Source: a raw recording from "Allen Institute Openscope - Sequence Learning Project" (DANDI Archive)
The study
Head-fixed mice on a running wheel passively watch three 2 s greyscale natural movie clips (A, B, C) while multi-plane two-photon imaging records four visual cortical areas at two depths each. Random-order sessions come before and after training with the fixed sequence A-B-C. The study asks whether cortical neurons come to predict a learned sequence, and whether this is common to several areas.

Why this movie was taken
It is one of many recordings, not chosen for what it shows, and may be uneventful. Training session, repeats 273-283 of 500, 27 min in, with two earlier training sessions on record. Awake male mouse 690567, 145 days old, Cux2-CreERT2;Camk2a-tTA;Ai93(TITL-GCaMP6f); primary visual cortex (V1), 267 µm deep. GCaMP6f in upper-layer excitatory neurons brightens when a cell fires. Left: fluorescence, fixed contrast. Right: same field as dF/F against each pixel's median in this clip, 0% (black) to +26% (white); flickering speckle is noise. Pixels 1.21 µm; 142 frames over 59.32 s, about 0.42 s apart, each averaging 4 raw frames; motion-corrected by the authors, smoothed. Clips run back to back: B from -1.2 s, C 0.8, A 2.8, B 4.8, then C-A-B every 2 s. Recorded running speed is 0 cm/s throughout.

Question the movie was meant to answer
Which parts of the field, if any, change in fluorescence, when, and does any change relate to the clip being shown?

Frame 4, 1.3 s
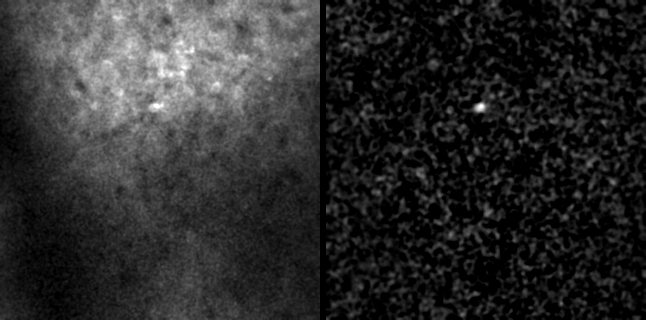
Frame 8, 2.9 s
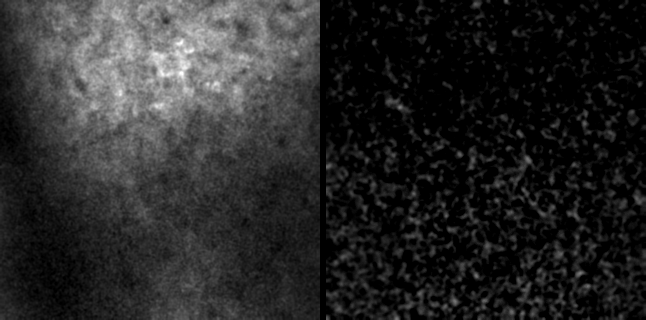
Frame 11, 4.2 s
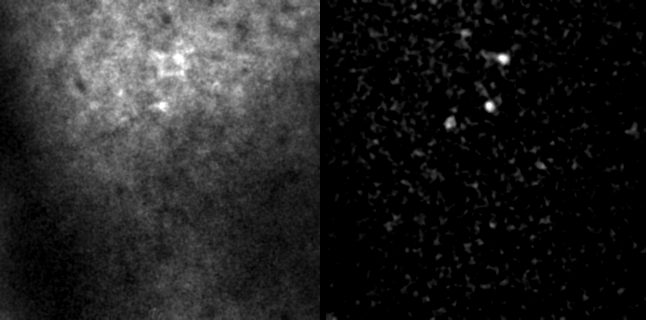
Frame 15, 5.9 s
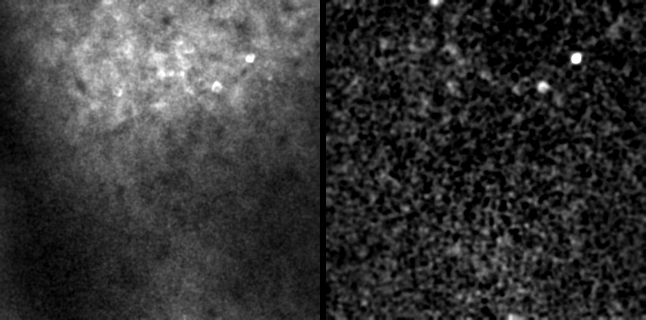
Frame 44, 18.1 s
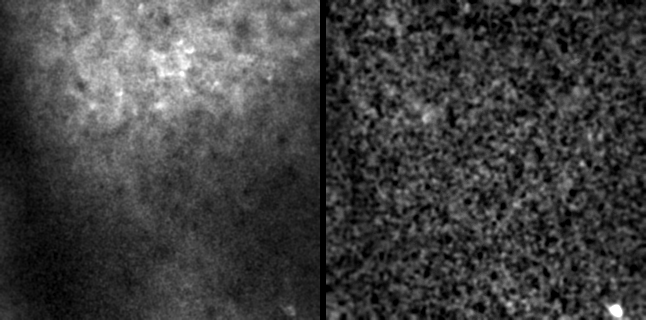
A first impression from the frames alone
The C and A neighbours succeed and fail in the same cycles. Pairing each C with the A that follows it, the C neuron responds in cycles 1, 2, 5, 8, 9 and 10 and the A neuron in cycles 1, 2, 3, 5, 8, 9 and 10. They agree in nine of ten cycles: both fail in 4, 6 and 7, and only cycle 3 differs. Different clips drive them about 2.5 s apart, so one shared image feature cannot explain the match. Slow shared gain, eye position, slight depth drift over adjacent cells, or sequence coupling (an A response more likely after a C response) could. Given the counts, one-sided Fisher p is about 0.03, but the test is post hoc and small.

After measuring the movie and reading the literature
Neighbouring neurons' matched response failures: possibly chance
Two neighbouring mouse visual neurons, each answering a different movie clip, responded or failed together in nine of ten repeats, but ten repeats of one chosen pair cannot separate a real link from chance or slow drift.

What cannot be tested comes first: eye position, pupil and the full 500 repeats are missing, and with ten cycles even a true correlation of 0.5 would be found less than half the time. The cause is therefore open.

What is seen: two neurons 12.7 µm apart take turns in each cycle. One fires about 0.8 s into clip C, the other about 1.35 s into clip A, some 2.5 s later. At 5 SD they agree in nine of ten cycles, Fisher p = 0.033, as the reader wrote. 'Fail' is too strong for the A cell in cycles 4 and 6, where it responds weakly; only cycle 7 is blank. Other thresholds give p from 0.08 to 0.40. Response sizes correlate at r = 0.57 (p = 0.043), but the largest are clipped by the display.

Chance is the leading account. The pair was chosen after looking: shuffled data contain an equally good binary pair in 17 % of runs, and by graded correlation this pair ranks third of 29, with a best pair as strong in 84 % of shuffles. Against chance, the same-cycle alignment beats all other circular shifts and no single cycle carries it.

Slow change in responsiveness is the runner-up. C predicts the A response one cycle later as well (r = 0.59), and removing a quadratic trend leaves r = 0.28. But the trends are not significant, and the A cell shows no autocorrelation, so drift is not demonstrated.

Movement or focus change is unlikely: shifts stay under 0.3 px and local structure is no different in poor cycles. The other 28 active cells do not follow the pair, and recorded speed is zero, so a field-wide gain change is unlikely. Sequence coupling has the right direction but gains no specific support; the A cell responded strongly in cycle 3 without C.

Of three other training movies, one was informative. In LM of the same mouse, cells preferring different clips co-vary (mean r 0.25, 668 pairs), and regressing running leaves 0.04, though more strong pairs remain than in shuffles. Behavioural state can therefore produce cross-clip matches there; this movie has no running. The same pair four days earlier, in random order, was not A- and C-preferring (the 'A cell' fired in 4 of 8 B clips and 0 of 6 A clips), so that session cannot test the link.

Shared variability and stronger correlation between neighbours are established (PMC4534383; PMC4040453). No paper on this dataset was found. What would be new, a learned C-to-A link, I put at 6 %.

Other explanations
Field-wide gain or arousal (about 8 %): event counts of the other 28 cells do not follow C (r = 0.12) or A (r = -0.04), and recorded speed is 0 throughout. Eye position, pupil and eyelid: not recorded here, untested; a gaze shift might spare other cells.
State can produce such matches elsewhere: in the LM movie, mean r is 0.25 over 668 different-clip pairs, falling to 0.04 after regressing running. Against a full running account, 12.4 % of pairs still exceed r = 0.566 after regression, versus 5.5 % in shuffles of the unregressed data.
Depth or lateral drift (about 4 %): shifts at most 0.25 px; cycles do not differ in correlation with the median image (local, cycles 4, 6, 7: 0.927, 0.913, 0.921; others 0.903-0.918); success versus fail quiet frames correlate 0.991, inside random splits 0.989-0.992. Small axial motion not excluded.
Crosstalk: the cells peak about 2.5 s apart without mirrored events. It cannot explain matched failures.
C-to-A sequence coupling (about 6 %): forward relation positive, A-to-next-C not; but C is not needed (A gave 30 % in cycle 3) and lag +1 is as strong.
Common input to neighbours: plausible, overlaps with subset gain, not separable here.

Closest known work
Nearest: PMC4534383 (opened, passages read), The Nature of Shared Cortical Variability: V1 trial variability is largely shared, through a multiplicative gain and an additive offset. Same: differently tuned cells rise and fall together. Differs: same-trial and population-wide; here one pair, responses 2.5 s apart, not population-wide.
PMC4040453 (opened, passages read): mouse V1 noise correlations are higher for nearer somata, while difference in preferred orientation shows no distance dependence. Differs: gratings, within-trial.
PMC8397750 (opened, passages read): V1 natural-movie responses are brief, precisely timed episodes of variable gain. Differs: weeks and populations.
PMC10849505 (opened, passages read): sequence training in V1 L2/3; representations sparser, less correlated, drifting within 30 min. Differs: passages read give no single-trial coupling of cells for successive elements.
Left as new: only the cross-clip, 2.5 s match in one pair, which is not shown to exceed chance.

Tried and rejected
Could the processing make it? Each frame averages 4 raw frames, which blurs a transient over about 0.4 s and cannot link events 2.5 s apart. The median baseline and smoothing act alike in all cycles. Fixed display contrast clips the large peaks, so sizes, not hits, are affected. The 59 s excerpt (10 of 500 repeats) can produce a chance match. No duplicate frames.
Same-field random-order movie rec_16015460 (registration r 0.94) as a test without fixed order: not usable. There the 'A cell' fired in 4 of 8 B clips, at B +1.4 to +1.7 s, and in 0 of 6 A clips; the 'C cell' fired above 5 SD in B and once in C. Changed tuning, loose tuning or mismatched clip labels cannot be separated, so 'A-preferring' and 'C-preferring' hold for this clip only.
Running in the LM movie was interpolated from 3 s means in the caption. Forward versus backward coupling over many pairs was not tested.

